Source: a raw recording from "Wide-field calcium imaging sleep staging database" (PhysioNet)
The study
A collection of GCaMP recordings from 12 mice at 16.81 Hz, scored by the authors in 10 s epochs as wake, NREM sleep, REM sleep or artefact; as its title says, it is for sleep staging from wide-field calcium imaging.

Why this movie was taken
It is one recording of many, from mouse Ms2. This minute was picked to hold a change of state if there was one, not for what it shows, and may be uneventful. The authors' scores for successive 10 s epochs are awake, awake, NREM sleep, awake, awake, awake. One view shows the whole dorsal cortex; the front appears to be up. GCaMP reports calcium; single cells are not resolved. Mid-grey is baseline, white +1.4%, black -1.4%; outside the brain is black. Contrast is fixed for this movie but differs between movies. The 504 frames cover 0 to 60 s (about 0.12 s each), each the mean of 2, enlarged 4-fold. No stimulus is mentioned; scale not recorded. The data are as processed by the authors: the whole-brain mean appears to have been removed, so shared slow waves are hidden and regions can look opposed.

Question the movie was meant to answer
Does the spatial pattern or timing of cortical calcium signals differ between epochs scored as wake and as NREM sleep, and if so where and when?

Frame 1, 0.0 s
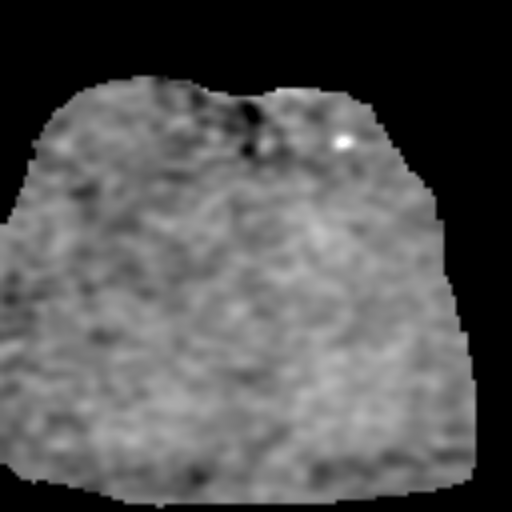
The dorsal cortex of mouse Ms2 lies in view, both hemispheres side by side, with frontal and motor areas toward the front, somatosensory cortex in the middle and flank, and visual and retrosplenial cortex at the back. GCaMP brightens when calcium enters active neurons, so each point pools the spiking and synaptic drive of many cells and their processes. In other work, ascending cholinergic and noradrenergic input in wake keeps cortical neurons depolarised and lets areas act fairly independently, whereas in NREM sleep that drive falls and neurons alternate together between active and silent periods, seen as slow waves. The recording asks whether regional patterns shift as the score goes from wake to NREM at 20 s and back at 30 s. With the whole-brain mean apparently removed, a shared wave would show only where areas differ from it.

At the start, in an epoch scored awake, no large area stands out: calcium is near baseline with fine mottling, and posterior cortex is at most slightly above the mean on both sides. The compact bright spot in one frontal area has no partner across the midline, and the dark spots at the frontal midline probably reflect vessels or residual noise; one frame cannot separate these from local activity.

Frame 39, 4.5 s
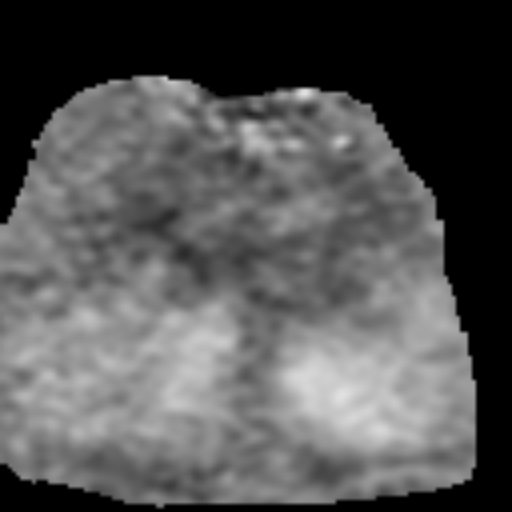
Within this epoch scored awake, the cortex separates into a posterior zone with relatively high calcium and a central zone with relatively low calcium, in several short swings rather than one build-up. Probable visual and parietal areas rise on both sides at 0.8 to 1.1 s, fall back to the mean, rise again by 3.1 s, and lead most strongly from 4.5 s, each time more on the side with the frontal spot; the midline strip between stays darker. Medial motor and somatosensory areas dip below the mean by 1.2 s and, with brief partial recoveries, stay mostly low on both sides. Between these posterior rises, around 2.3 to 2.7 s, lateral frontal cortex leads instead, mainly opposite the spot.

The matched timing across hemispheres suggests callosal coupling or shared thalamic and neuromodulatory input. Reversals within a second or two fit shifting regional drive, perhaps with movement or arousal, though behaviour is not shown. Mean removal could exaggerate the central fall as posterior cortex rises.

The frontal spot stays fixed for seconds before fading, and the nearby midline speckle repeatedly changes sign; both are probably vascular or residual noise.

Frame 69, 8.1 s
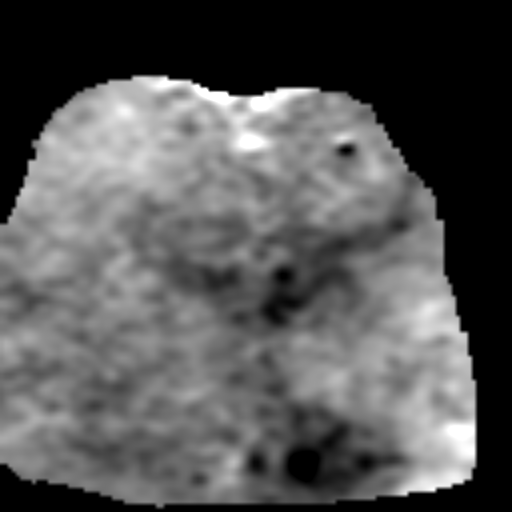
Posterior cortex on the side with the frontal spot, still scored awake, keeps strengthening and then loses its lead quickly. Probable visual cortex there reaches its highest level near 5.8 s, lateral parietal cortex near 6.9 s, while the opposite side stays weaker, dips at 5.6 s, partly recovers at 6.4 s and then fades. Drive therefore seems to be set partly within each hemisphere, as well as by input common to both.

From 6.8 to 7.4 s the visual lead on the spot side drops to about a third, medial motor and somatosensory areas, already low, fall to their deepest yet on both sides and more strongly on the spot side, and frontal areas rise. This may be another shift in drive like the earlier ones, with mean removal sharpening the opposition.

By 8.1 s a different pattern has appeared within about 0.3 s: thin branching dark lines, a dense dark patch at the back and bright rims at the front and flank. These probably reflect tissue displacement or blood-volume change along vessels, perhaps from the mouse moving, rather than neuronal silencing. The frontal lead and sensorimotor low precede them by nearly a second, so that pattern is not a product of the disturbance. The frontal spot, dark by about 6 s, also favours a non-neuronal origin.

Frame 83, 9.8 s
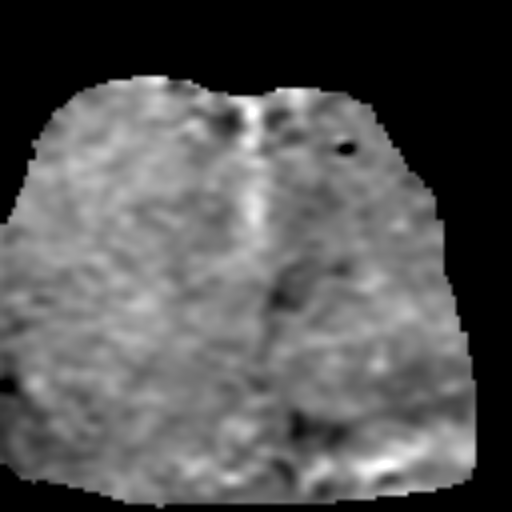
The brain and its surface vessels probably go through a brief mechanical or blood-volume disturbance and then largely recover, while the neuronal signal shows little regional pattern of its own. The dark branch running from the central midline to the flank, on the frontal-spot side, deepens within about 0.2 s, peaks around 8.3 to 8.7 s, and breaks up by 9.5 s. Its course suggests a surface vein draining toward the sagittal sinus. The midline brightens beside it, then narrows to a strip along the probable sinus. Such paired opposite changes at vessel borders, with so fast an onset, favour tissue shift over functional hyperaemia, which in other work builds over about a second; slower blood-volume change may add to the recovery. A body movement would fit the awake score, but none is shown.

By 9.8 s most cortex between vessels is near the mean. The posterior margins remain uneven, and the frontal spot stays dark, so not everything recovers together. Calcium differences during this burst should not be read as a wake pattern.

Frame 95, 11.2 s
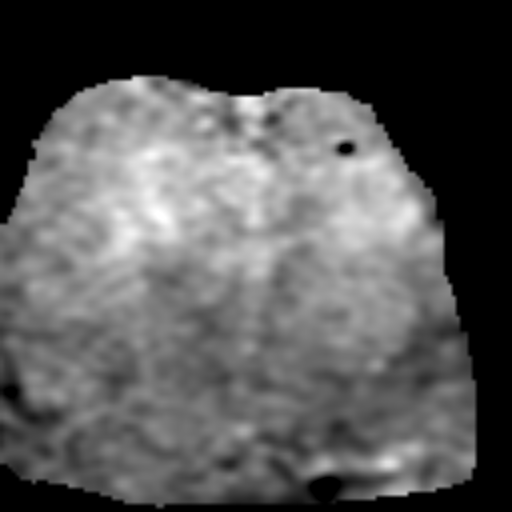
Frontal motor and anterior somatosensory cortex gains calcium relative to the rest as the second awake epoch opens, while posterior cortex falls below the mean, roughly the reverse of the pattern at 4.5 s. The rise is uneven at first: from about 10.3 to 10.7 s it is clearer in the hemisphere opposite the frontal spot, and by 11.2 s both sides carry broad high patches. Probable visual and lateral parietal cortex on the spot side is already low by 10.0 s, so the two zones do not simply mirror each other in time.

The broad, bilateral spread, crossing vessel paths, favours shared drive to sensorimotor circuits, perhaps linked to movement or arousal. Because it comes 2 to 3 s after the disturbance, incompletely corrected blood-volume change could also contribute, and mean removal may deepen the posterior fall.

The bright midline strip fades from 10.5 s, consistent with vascular recovery, but the dark frontal spot persists and another grows at the back edge, so some non-neuronal signal remains.

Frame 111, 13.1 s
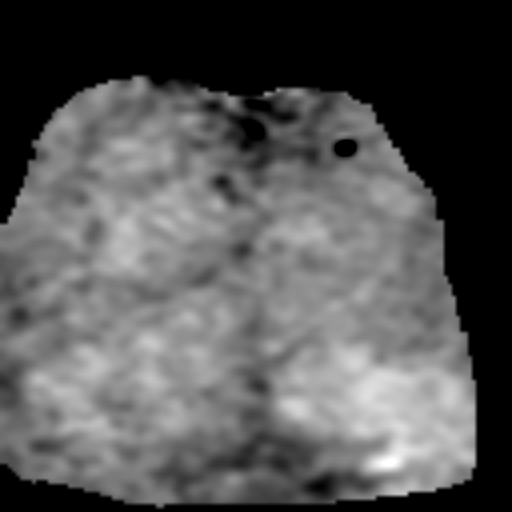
Frontal motor and anterior somatosensory cortex holds relatively high calcium until about 12.8 s, then loses that lead within roughly 0.4 s as posterior cortex rises above the mean, still in an epoch scored awake. During the plateau the signal is strongest in a compact patch opposite the frontal spot, probably motor or forelimb somatosensory cortex, with a weaker, more lateral counterpart on the spot side that is already declining from about 12.2 s. Lasting over 2 s, the pattern suggests sustained drive to sensorimotor circuits, though slow blood-volume change remains possible.

The posterior rise is broad and bilateral but strongest in probable visual and lateral parietal cortex on the spot side, climbing by about 1.1% in under 0.4 s. GCaMP can rise this fast when a population is recruited together, and mean removal would then push frontal areas down. However, the frontal midline and the probable sinus darken over the same few tenths of a second, so another tissue shift or vascular change may contribute. The bright posterior edge on the spot side predates the switch and is probably residual vascular signal.

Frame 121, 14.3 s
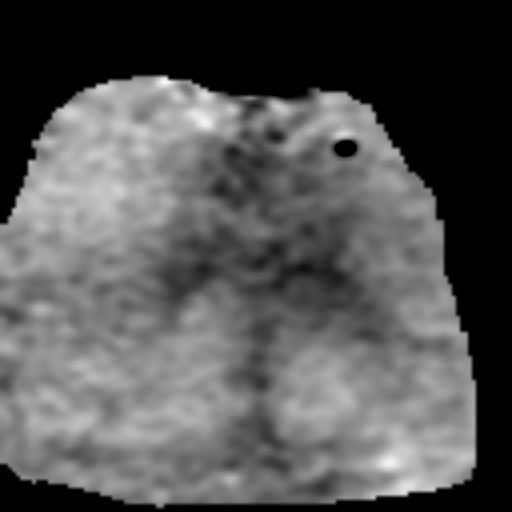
Medial motor and somatosensory cortex loses calcium relative to the rest on both sides, still in an epoch scored awake, after the posterior rise has passed its peak. Probable visual and lateral parietal cortex on the spot side is highest around 13.4 s and subsides by 14.0 s, leaving both posterior areas only modestly high. The medial fall begins around 13.7 s, as the posterior lead declines, and deepens through 14.3 s into matching patches beside the midline. Lateral frontal cortex rises over the same half second, almost entirely opposite the spot.

This central fall resembles those near 3 s and 7 s, so it may be a recurring bilateral network pattern. Reduced shared drive, with indicator decay slowing the visible fall, is a likely cause; mean removal could instead expose areas that joined a widespread rise less. Because it deepens while posterior cortex is itself falling, it is not just the mirror of a posterior rise.

The posterior rise filled cortex between vessels, which favours neurons, but a vessel-like dark branch and dark frontal midline at 13.4 s leave a vascular contribution possible.

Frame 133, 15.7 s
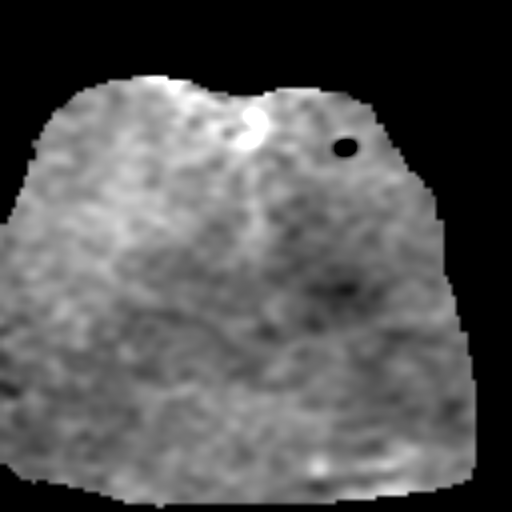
Medial motor and somatosensory cortex recovers unevenly, turning the matched central fall into a mostly one-sided one, still in an epoch scored awake. Opposite the frontal spot, the low patch is weaker from about 14.6 s and then holds at roughly a third of the depth reached on the spot side. On the spot side it contracts and deepens over probable hindlimb or trunk somatosensory cortex, reaching about 1% below baseline from 14.8 s and staying there; the fainter patch at 15.7 s is a single-frame step, too brief to count as recovery. Posterior cortex on that same side stays relatively high to about 14.8 s, then drifts toward the mean.

A common input may have started the fall, with local circuits or thalamic drive in each hemisphere setting how long it lasts. The patch holds its place for about a second and is broader than the dark vessel lines at 8 s, so reduced neuronal drive is plausible, though local blood volume could contribute.

The frontal midline turns from dark to very bright after 14.8 s, with a narrow strip behind it. This follows the probable sinus and fits a vascular change or tissue shift better than neuronal activation.

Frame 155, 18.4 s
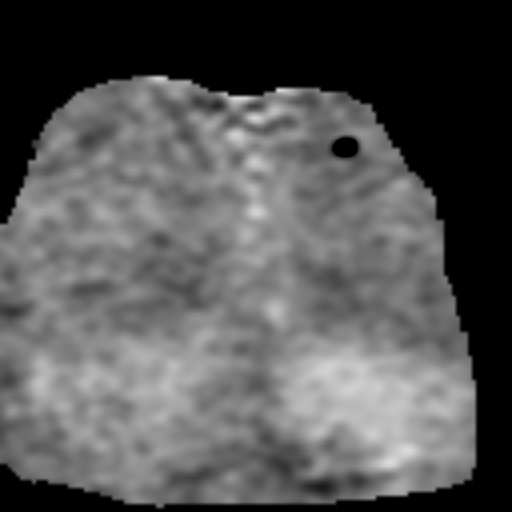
Somatosensory cortex holds its low calcium for more than a second longer and recovers abruptly before posterior cortex becomes relatively active, still in an epoch scored awake. The probable hindlimb or trunk area on the frontal-spot side stays 0.7 to 1.0% below baseline through 16.9 s, no deeper than before, while its counterpart across the midline deepens to its own low at the same time. The fall is therefore one long event that becomes more bilateral. Both sides lose most of it within about 0.3 s at 17.1 s. Matched sites and a matched ending suggest reduced input common to both hemispheres, with unequal local strength.

Probable visual and lateral parietal areas rise briefly at 16.9 to 17.0 s, return to or below the mean by 18.0 s, then climb within about 0.4 s to a clear lead by 18.4 s, more on the spot side, as frontal cortex falls; retrosplenial cortex stays lower. The sensorimotor low ended more than a second before this posterior rise, so mean removal alone cannot explain both. The posterior pattern resembles 4.5 s, so it does not by itself mark approaching NREM.

The bright frontal midline fades unevenly after 17.1 s, probably as vascular signal recovers.

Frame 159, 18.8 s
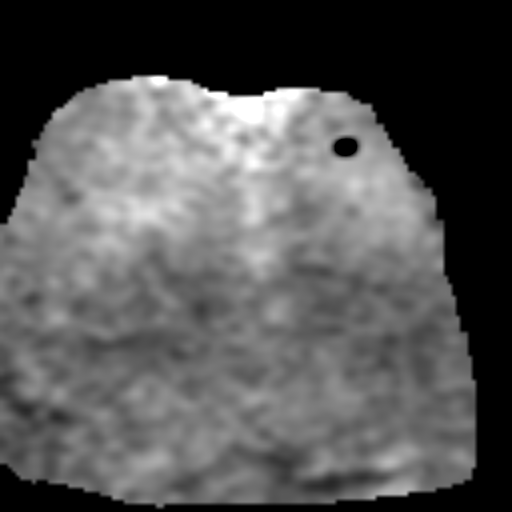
Sensorimotor cortex goes through a fast, bilaterally matched swing in calcium, about a second before the first epoch scored NREM. Posterior cortex is still relatively high at 18.6 s when medial motor and somatosensory areas begin to darken strongly on both sides. They are lowest at 18.7 s, deepest in probable hindlimb or trunk cortex on the frontal-spot side, and lose most of that contrast by 18.8 s. By then, frontal and anterolateral areas lead on both sides and posterior cortex has sunk to or below the mean.

The medial fall is about 0.6% in a quarter of a second and reverses as fast. Two readings fit: a brief shared drop in firing that is deepest in medial areas, if this GCaMP decays quickly enough, or a widespread activation that reaches them late, which mean removal turns into a dip. It could be a hidden slow wave of drowsiness or a wake event; smaller bilateral swings of similar speed already ran through the first 4 s of scored wake, which weakens the case for sleep. The intense frontal midline signal probably remains partly vascular, but the broader lateral rise favours neurons.

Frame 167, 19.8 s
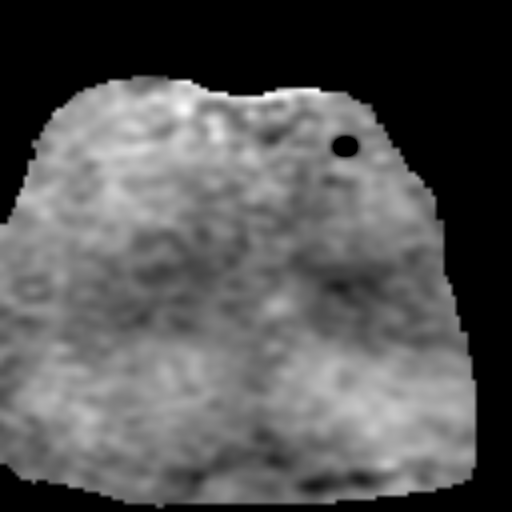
Sensorimotor cortex now repeats the fast bilateral swing, so the one at 18.7 s was not isolated. Medial motor and somatosensory areas fall below the mean on both sides by 19.2 s, largely even out by 19.4 s, and fall again at 19.5 to 19.6 s before easing by 19.8 s. Each time the low is deeper in probable hindlimb or trunk cortex on the frontal-spot side, while visual and lateral parietal cortex is relatively high. Lows 0.4 to 0.5 s apart suggest a rhythm a little above 2 Hz, though three cycles are few.

Probably thalamocortical and callosal circuits are alternating between active and quieter periods, and mean removal leaves only the regional differences in timing or strength. This rate lies within the delta range, but in other work synchronized cortical states with delta activity occur in quiet waking as well as NREM sleep (PMC6476345). Weaker swings with a similar sensorimotor-against-posterior layout ran through the first 4 s of scored wake, so this is better read as a swell in a recurring rhythm than as the start of sleep. Breathing or aliased heartbeat could also pulse this fast, yet the broad paired patches do not follow vessels. The frontal midline signal fades separately, supporting its vascular origin.

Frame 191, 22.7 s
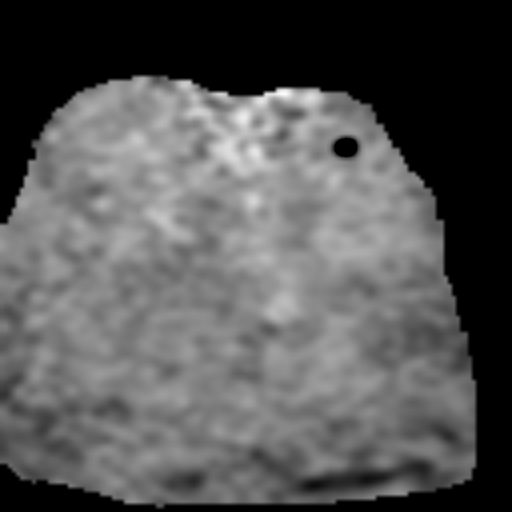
Frontal and anterolateral cortex takes over from posterior cortex as the epoch scored NREM begins. Probable visual and lateral parietal areas still lead on both sides at 20.3 s, but fall to or near the mean by 20.6 to 20.8 s as frontal cortex rises in both hemispheres. This frontal lead lasts through 22.3 s. Medial motor and somatosensory cortex stays low behind it, deepening into paired patches at 21.7 s, while smaller high areas flank the darker retrosplenial strip. By 22.7 s most of these differences have gone.

Shared thalamic or neuromodulatory drive probably favours frontal circuits here, and in other work NREM slow waves often start frontally. Still, a frontal lead also appeared in wake near 11 to 13 s, though anterior somatosensory cortex was high then, so this is not an NREM signature. The even map at 22.7 s could mean all areas are quiet or all active together, since mean removal hides both.

The fast bilateral sensorimotor swings do not grow with the score: after 20 s they shrink to about half their size at 18.7 to 19.8 s and become irregular, while the medial low becomes a sustained one lasting nearly 2 s. If drowsiness produced the earlier rhythm, the scored onset of NREM did not strengthen it in these regional differences.

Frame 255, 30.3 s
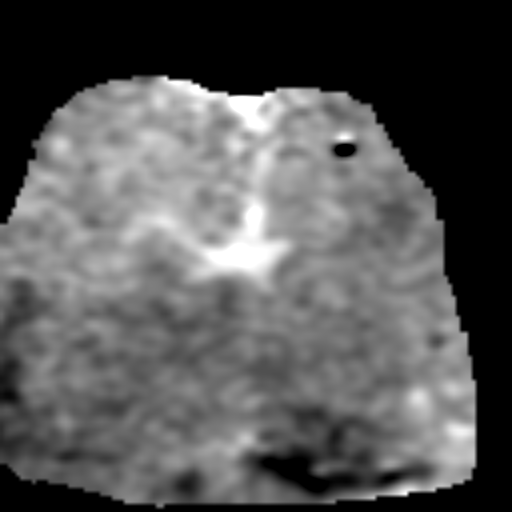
Frontal and sensorimotor cortex leads again during the epoch scored NREM, first on both sides, then mostly in one hemisphere, then frontally on both sides again before a disturbance at the return to wake. Frontal areas are high on both sides at 24.0 to 24.7 s. By 25.4 s the lead has moved back into sensorimotor and probable hindlimb or trunk cortex on the frontal-spot side, with little match opposite and posterior cortex low; it wavers at 26.5 s but lasts to about 28.3 s. From 29.1 s frontal cortex leads bilaterally while paired medial somatosensory areas sink, much as at 21.7 s. Thalamocortical drive probably favours anterior circuits, partly set within one hemisphere, but wake showed similar leads near 11 to 13 s. The fast bilateral swings stay small, below half their size at 19 s.

By about 28.6 s the frontal spot has split into adjoining bright and dark halves, suggesting tissue shift before the score changes. At 30.3 s, just into wake, a bright midline strip ends in a branched patch, appearing within about 0.2 s, and the back edge darkens. This sharp, vessel-like form favours movement or blood-volume change, perhaps with arousal; in other work surface arterioles constrict on brief arousals from NREM sleep (PMC9941497). Medial neuronal activity could contribute.

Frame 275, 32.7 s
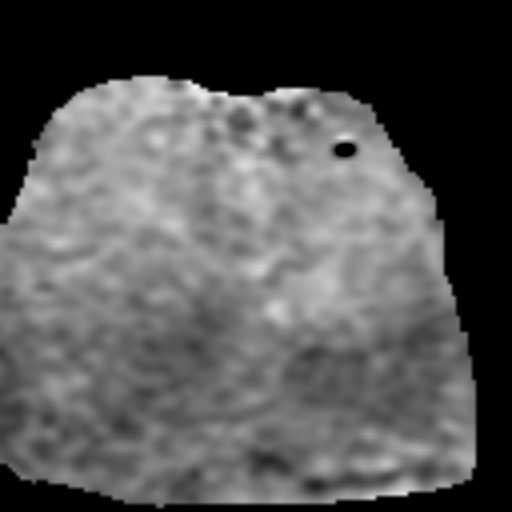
Anterior cortex restores a two-sided calcium lead over posterior cortex after the disturbance, now in an epoch scored awake. The branched midline patch loses more than half its signal within about 0.3 s, leaving a narrow midline strip that fades only slowly and is still visible at 32.6 s; most of the dark back-edge patch also retreats by 31.1 s, leaving paired bright and dark lines. A rapid loss plus a slow remainder fits tissue shift with some blood-volume change, perhaps from movement on arousal.

Frontal cortex opposite the spot never loses its lead, whereas frontal cortex on the spot side drops to the mean from 30.3 to 31.2 s and recovers by about 32.0 s. The high zone then extends back on the spot side, over probable hindlimb or trunk cortex, with probable visual cortex distinctly low behind it, and this holds at 32.7 s; the matching somatosensory area opposite stays near or below the mean. The broad areal shape favours sustained thalamocortical drive, though delayed blood-volume change is possible, as after the 8 s disturbance. The same layout, including the one-sided backward extension, appeared at 25 to 28 s in NREM, so it does not separate the states; either cortical patterns overlap between them or drowsiness outlasts the score.

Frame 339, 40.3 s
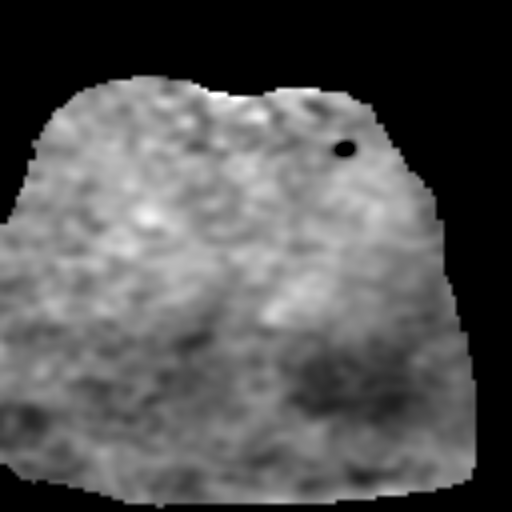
Sensorimotor cortex keeps its calcium lead over posterior cortex for most of this epoch scored awake, but the source of that lead shifts. It is strongest at 33.3 to 34.3 s in hindlimb-to-lateral sensorimotor cortex on the frontal-spot side, with a smaller patch opposite, and weakens by 35.2 s. At 36.1 to 36.6 s the opposite side leads slightly. The pattern is weak from 37.8 to 39.0 s, then rises again on both sides by 40.0 s. Probable visual and lateral parietal cortex on the spot side stays low throughout and is lowest at 40.2 s as the anterior lead returns, so mean removal may link those two; the low does not lift when the lead lapses near 38 to 39 s, however, which suggests visual cortex is quieter in its own right.

Sustained thalamocortical drive to sensorimotor circuits, varying by hemisphere, is likely; slow blood-volume change could contribute. This layout, seen in NREM, now persists through scored wake, weakening it further as a state marker.

A branched signal flares across the midline for about 0.4 s near 37.3 s, with a bright margin at the opposite flank just before. Its shape and speed recall the 30.3 s disturbance on a smaller scale, so a brief movement or vascular change is likelier than neuronal activity. A small medial focus on the spot side stays bright throughout and could be vascular.

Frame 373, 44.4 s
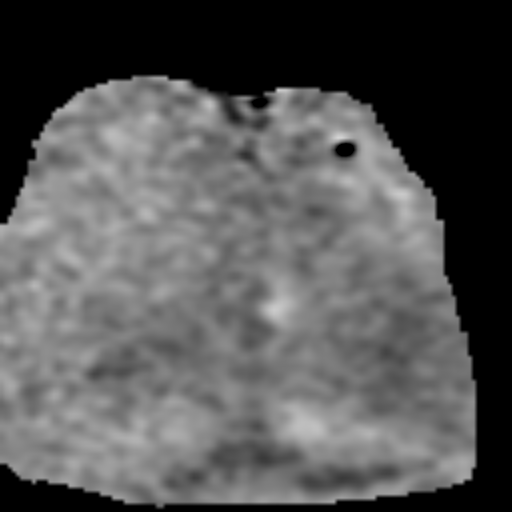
Somatosensory cortex concentrates its activity close to the midline, then loses most of its lead, still in scored wake. Probable hindlimb or trunk cortex on the frontal-spot side strengthens from 41.0 s and peaks around 42.0 s with a broader, weaker sensorimotor rise opposite; both weaken by 43.1 s, leaving a small medial remnant by 44.4 s. Probable visual cortex on the spot side recovers only partly by 41.6 s, sinks again at 42.1 s with the somatosensory peak, and returns close to the mean by 42.8 s as the patch subsides. The two therefore move largely in opposition, and mean removal may sharpen the peak, although the patch first grows while visual cortex is still recovering.

Thalamocortical drive to body-related circuits probably peaks and subsides, perhaps with posture or movement, which are not shown. The fixed remnant could be a focal active area or residual vascular signal. Medial posterior areas become modestly high on both sides by 44.4 s, a partial shift backward.

The frontal midline darkens sharply by 41.9 to 42.3 s, and the dark back-edge strip persists, probably vascular change or tissue shift; slow blood-volume change could therefore contribute to the somatosensory peak.

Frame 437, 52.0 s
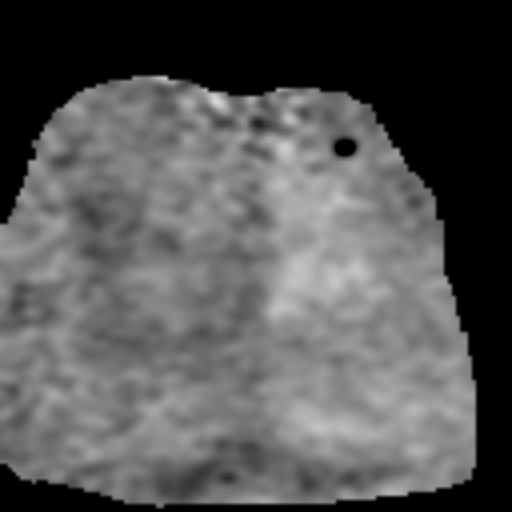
Somatosensory cortex on the frontal-spot side activates again, and by 52.0 s relatively high calcium spreads through much of that hemisphere, still in scored wake. Frontal areas lead on both sides from 45.0 to 46.3 s. At 46.5 s that lead collapses and, within about 0.3 s, probable hindlimb or trunk cortex forms a strong, rounded patch with a weaker counterpart opposite, as frontal cortex sinks below the mean. A sensorimotor band then spans both hemispheres, fading near 48.2 s and strengthening again from 48.8 to 50.2 s, before it subsides by 50.7 s. Frontal and sensorimotor cortex on the spot side leads at 51.2 to 51.6 s, and by 52.0 s that hemisphere is higher from motor to posterior cortex, with a sharp edge at the midline.

The fast-forming patch suggests local thalamocortical recruitment, perhaps from body input or movement, which are not shown. The later split suggests that callosal coupling does not always keep the hemispheres matched, though mean removal may deepen the opposite low, and tissue tilt or unequal blood volume could produce such a hemispheric step. A medial focus keeps returning to one site, leaving a vascular contribution possible.

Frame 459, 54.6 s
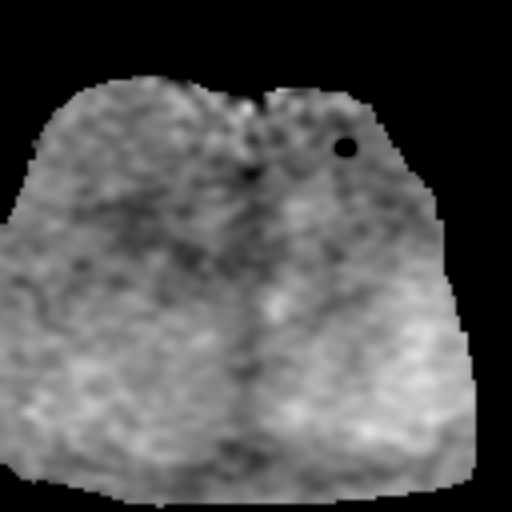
Activity in the frontal-spot hemisphere shifts from medial to lateral and posterior cortex, and posterior cortex opposite joins later, still in scored wake. Medial motor and probable hindlimb or trunk cortex strengthens through 52.8 s. By 53.3 s the high zone reaches lateral somatosensory cortex, perhaps including whisker areas, and by 53.8 s it fills lateral parietal and probable visual cortex while motor areas fall. The lateral zone weakens at 54.2 s. At 54.6 s posterior cortex leads on both sides, still more on the spot side.

Probably corticocortical and thalamic input recruits areas in sequence, or separate drives overlap; views about 0.5 s apart cannot prove a travelling wave. The shift within one hemisphere makes simple tissue tilt a less likely cause of the step at 52.0 s, although blood volume could still contribute.

From 53.8 s an oblique low band opposite resembles a vessel path, but broader frontal lows suggest reduced relative drive too. The medial focus persists at 53.8 s as its surroundings fall, fades at 54.2 s, then returns, so its origin stays open.

